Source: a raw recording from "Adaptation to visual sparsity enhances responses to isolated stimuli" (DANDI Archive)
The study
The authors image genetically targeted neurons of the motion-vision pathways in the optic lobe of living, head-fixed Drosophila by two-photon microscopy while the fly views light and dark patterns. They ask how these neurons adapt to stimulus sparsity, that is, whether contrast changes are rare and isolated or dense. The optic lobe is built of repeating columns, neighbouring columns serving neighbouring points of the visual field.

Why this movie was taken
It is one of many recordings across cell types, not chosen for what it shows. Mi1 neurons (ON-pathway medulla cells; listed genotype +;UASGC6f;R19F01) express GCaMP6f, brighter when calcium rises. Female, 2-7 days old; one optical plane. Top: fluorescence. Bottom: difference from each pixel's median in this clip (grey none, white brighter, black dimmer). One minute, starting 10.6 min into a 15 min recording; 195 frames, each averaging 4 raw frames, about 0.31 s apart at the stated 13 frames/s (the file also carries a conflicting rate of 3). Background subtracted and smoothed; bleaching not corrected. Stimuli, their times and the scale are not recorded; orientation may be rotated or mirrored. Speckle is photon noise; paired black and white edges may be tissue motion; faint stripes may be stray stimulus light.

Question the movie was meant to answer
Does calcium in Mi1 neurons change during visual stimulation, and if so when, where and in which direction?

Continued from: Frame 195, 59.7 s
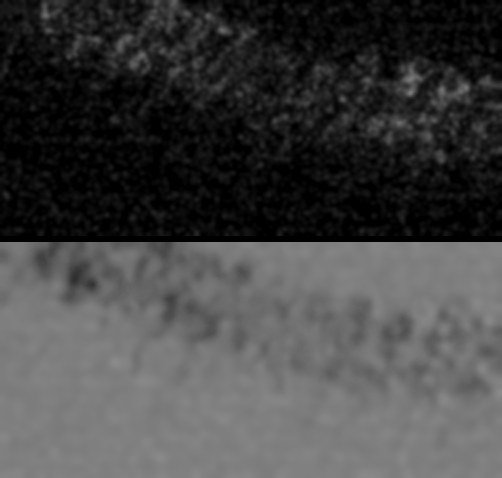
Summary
Mi1 neurons carry the ON signal of each medulla column. From other work, light reduces L1's glutamate release, so Mi1 is freed from inhibition, with GABA receptors also contributing (PMC6845231); it depolarises, takes up calcium and excites T4. Here GCaMP6f reported repeated calcium transients along a row of such columns. In the first 13 s, row-wide rises (4.0, 7.7-8.0 s) alternated with rises in particular groups (2.8, 4.3, 11.7-12.6 s). From about 18 to 47 s the columns mostly rose and fell together, with row-wide peaks 70-80% above the median at 20.0, 22.2, 34.2, 40.6 and 44.6 s. At 47.7-48.0 s this changed: two groups of columns gave the strongest rise of the minute, the row averaging more than double its median, while the outermost tip-end columns fell and those between the groups soon went quiet. The same two groups rose again until about 57 s. Shared lows came at 6.5, 9.2, 15.7 and 59.7 s. Probably changing light repeatedly lifted and restored L1's inhibition, broadly or locally. Small displacements also altered which neurites were visible.

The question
The movie answers this partly. Mi1 calcium clearly changes in both directions relative to the clip median, along the labelled row and within particular column groups. The row-wide rise at 34.2 s and fall by 34.5-34.8 s show the first well. The rise of two groups at 47.7-48.0 s while the outermost columns fell shows column specificity that one flash or arousal signal explains poorly. Whether stimulation caused these changes is not shown, because stimulus times are missing and the rises here keep no clear period. Another Mi1 recording from this dataset shows seven row-wide rises about 2 s apart, as a timed stimulus would produce, so such drive is plausible. Stimulus sparsity cannot be tested. Lows, including 59.7 s, need not lie below true rest, and small or paired-edge changes may be displacement.

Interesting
1. Decay speed differs: about 70% of the excess is lost within 0.3 s at 34.5 s, but the far half needs about 1.2 s to lose a similar share after 48.0 s, slower than the inner tip-end group at the same time. This could separate abrupt dimming from adaptation under steady light. Confidence is moderate for the difference, low for the cause. Present steps of varied duration with logged times, imaging faster alongside a voltage indicator.

2. The outer tip-end cluster stays low for roughly 10 s (about 48.3-58.2 s) beside active columns, after falling just as they rose. Dim light through L1, or lateral inhibition from neighbouring columns, could do this. Confidence is low to moderate. Map receptive fields, then stimulate neighbours alone. Removing GluClα from Mi1 alone leaves its ON response intact (PMC6845231), so a test of the cause should remove GluClα and the GABA receptor Rdl from Mi1 together.

3. One far-half arbor is dim relative to its neighbours from about 15 to 32 s and unusually bright after 50 s. It also swings from 46% below to 107% above its median within the first 5 s, too fast for slow plane drift. Arbors stay recognisable in every low with only a slight sideways shift, and the best-seen axon-like process keeps pace with the row until 48 s. Column-specific input is therefore at least as likely as drift, and both may contribute. Confidence is low. Co-express a calcium-insensitive red marker and image several planes.

